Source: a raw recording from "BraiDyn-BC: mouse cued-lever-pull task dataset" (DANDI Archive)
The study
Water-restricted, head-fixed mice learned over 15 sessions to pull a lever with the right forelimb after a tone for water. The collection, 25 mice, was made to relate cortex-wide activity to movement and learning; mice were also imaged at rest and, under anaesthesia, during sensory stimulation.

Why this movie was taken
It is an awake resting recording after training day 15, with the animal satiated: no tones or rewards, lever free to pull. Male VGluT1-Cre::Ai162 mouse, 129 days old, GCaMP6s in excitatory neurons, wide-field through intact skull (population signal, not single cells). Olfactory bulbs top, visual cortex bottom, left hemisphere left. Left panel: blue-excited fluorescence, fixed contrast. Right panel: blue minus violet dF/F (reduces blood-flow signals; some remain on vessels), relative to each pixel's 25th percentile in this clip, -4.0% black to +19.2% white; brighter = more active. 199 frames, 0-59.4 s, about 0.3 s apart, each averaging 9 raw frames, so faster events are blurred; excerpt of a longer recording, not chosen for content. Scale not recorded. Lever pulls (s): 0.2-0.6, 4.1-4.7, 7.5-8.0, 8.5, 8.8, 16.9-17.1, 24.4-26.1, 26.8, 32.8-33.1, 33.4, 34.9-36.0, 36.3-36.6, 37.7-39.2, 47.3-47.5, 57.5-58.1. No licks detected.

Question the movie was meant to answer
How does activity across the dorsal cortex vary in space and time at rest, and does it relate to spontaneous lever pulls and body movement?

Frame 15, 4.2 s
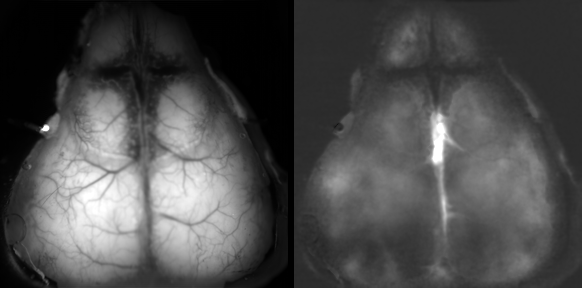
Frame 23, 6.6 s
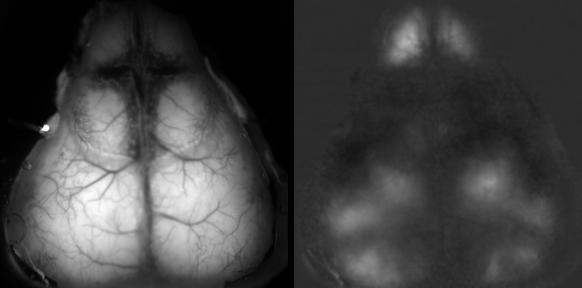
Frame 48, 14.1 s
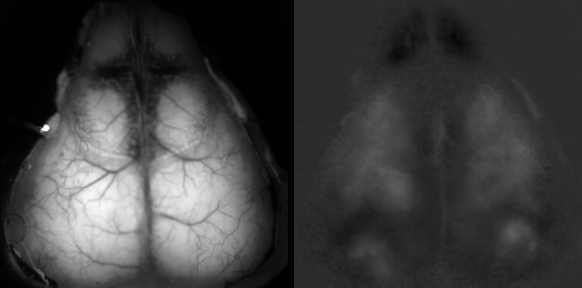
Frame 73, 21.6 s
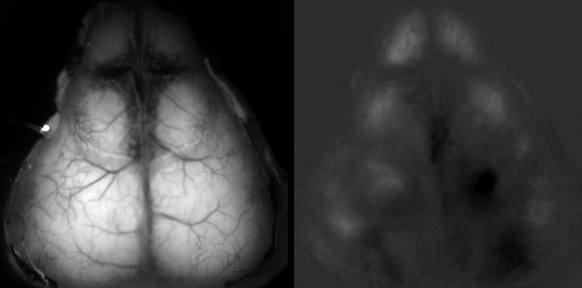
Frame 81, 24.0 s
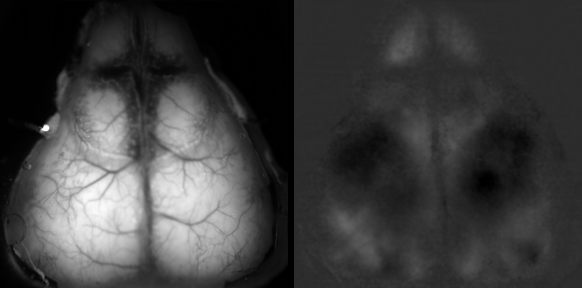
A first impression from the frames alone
A somatosensory trough precedes three spontaneous pulls by a similar interval. Limb and trunk cortex is below baseline on both sides at 3.3, 23.7 and 46.5 s, and pulls begin at 4.1, 24.4 and 47.3 s, so the lead is about 0.7-0.8 s each time. In the first two cases the cortex then swings to broad activation within about a frame of onset; the third rise is weaker. The notes describe these troughs one at a time and do not compare their lead times. Possible readings are gating of sensory cortex before self-initiated movement, or a quiet state from which an arousal pulse launches movement. Against a fixed link, troughs at 18.6 and 28.8 s are not followed by a prompt pull, the 54.0-56.4 s trough starts over 3 s early, and the 16.9 and 32.8 s pulls lack a clear limb trough. Three cases could be chance.

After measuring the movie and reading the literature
Limb cortex quiet before some voluntary lever pulls
In one resting mouse, the brain area that senses the limbs and trunk was clearly low before four of seven well-separated unprompted lever pulls, but the timing varied, similar lows came without pulls, a second mouse did not show it, and a decrease before pulls is already published.

The boldest claim kept is small: in this clip four of seven isolated, unprompted pulls followed a clear bilateral low in limb and trunk somatosensory cortex, one followed a shallow low and two did not. The decisive test, movement, pupil and calcium at full frame rate around many isolated resting pulls, could not be run.

The three reported dips are real. Left/right signal reaches -3.4/-2.2% at 3.3 s, -2.4/-3.5% at 23.7 s and -2.8/-1.2% at 46.8 s, and all three appear in uncorrected blue fluorescence. Averaging and display did not create them, but zero is the clip's 25th percentile, so 'below baseline' does not mean inhibited.

The similar interval fails. Leads are 0.65, 0.55 and 0.35 s for the chosen three and 0.35-1.85 s for all seven. Troughs near 19-21 and 29-30 s led to no prompt pull.

Chance depends on the comparison. Shifted onsets give p = 0.007 for depth; times equally long after a pull give p = 0.07, and 0.21 for frequency; moving the regions gives 0.045-0.113. The second resting mouse goes the other way, with a pull after 1 of 29 low frames against 12 of 106 others. Five movies pooled are marginal, p = 0.04-0.09.

I favour a lull (about 60%). Limb cortex follows movement (r = 0.82-0.93 in three movies), and large rises without a pull begin about as low as rises with one (ranks 0.22-0.24 against 0.20). Several results pull the other way. During the longest still stretch 80% of frames were above zero. Pull chance was higher after lows in four of five movies. Answered tones, but not missed ones, followed lower signal than matched quiet, although two of seven had a burst in between and the other five come from one mouse. A readiness state therefore stays at about 30%. Gating is untested, and the whole cortex was as low as the limb area.

The nearest paper, Mitelut and colleagues (PMC9671502), reports a decrease in motor and upper-limb cortex before rewarded self-initiated pulls, starting about five seconds earlier, and pulls favouring particular phases of slow activity. What would be new is a shorter low without reward, which one clip does not establish. The dataset paper, in passages read, uses resting sessions only for pull counts; its Fig. 7 aligns one task session to pulls and could not be viewed.

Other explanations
1. Readiness or pre-action decrease, as published in PMC9671502: about 30%. For: mean limb signal falls from about 2.4% to -0.7% between 1.8 and 0.6 s before onset; hit tones follow lower limb signal than misses; hazard higher after lows in 4 of 5 movies. Against: 2 of 7 isolated pulls lack it, the second resting mouse goes the other way, part of the fall is decay of the previous bout (4.1 s pull), and it is not limb-specific.
2. Sensory gating before self-made movement: about 3%. Untested: no sensory probe. Against: limb signal is already rising 0.35 s before 2 of 7 pulls; whole cortex ranks as low; lows precede answered tones too.
3. Quiet state launched by an arousal pulse: about 5% as a separate claim; overlaps with the lull and readiness accounts. Untested: no pupil trace.
4. Violet subtraction artefact as the whole account: about 2%. Against: 3 of 3 dips appear in raw blue. It does change depth.

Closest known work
- PMC9671502 (Mitelut et al. 2022, eLife; opened), the nearest. Same: head-fixed mice, wide-field calcium, self-initiated lever pulls with the right paw, limb somatosensory cortex; activity in motor, upper-limb and retrosplenial cortex decreases before pulls ('single negative phase'), and pulls favour crest or rising phases. Differs: water-rewarded pulls, 3 s lockout, decrease from about -5 s, trial averages, no haemodynamic correction. Isolated non-pull paw movements there follow an increase from about -2 s. Left as new, if it held: a shorter low before unrewarded pulls in a sated mouse, with violet correction; 4 of 7 pulls in one clip do not establish that.
- PMC10120783 (Res Sq 2023; opened): marginal cortex-wide decreases before spontaneous locomotion. Differs: 3 s averages, locomotion.
- PMC7758730 (Jacobs et al. 2020; opened): slightly lower mean baseline fluorescence before Choice than Miss trials, with the strongest state effect in somatomotor cortex. Differs: stimulus-driven tasks.
- PMC12871110 (opened): cortex-behaviour correlation in the second before spontaneous forepaw movement; no limb trough in the passages read.

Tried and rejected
- Fixed 0.7-0.8 s lead: rejected; 0.35-1.85 s over 7 pulls.
- Below zero as evidence in itself: rejected; zero is the 25th percentile.
- Shifted-onset p = 0.007 as proof: not enough, as isolated pulls are selected to follow quiet.
- Pure violet artefact: rejected from raw blue.
- Limb specificity: not found.
- 'Cued pulls start equally low, so the dip is only a lull', from my first draft: weakened. Pre-tone minima are below zero in 7 of 7, but only 5 of 7 were still low at the tone, and misses were not low.
- The 54.0-56.4 s trough as a counterexample: it ends shortly before the 57.5 s pull, so it fits a loose link but contradicts a fixed lead.

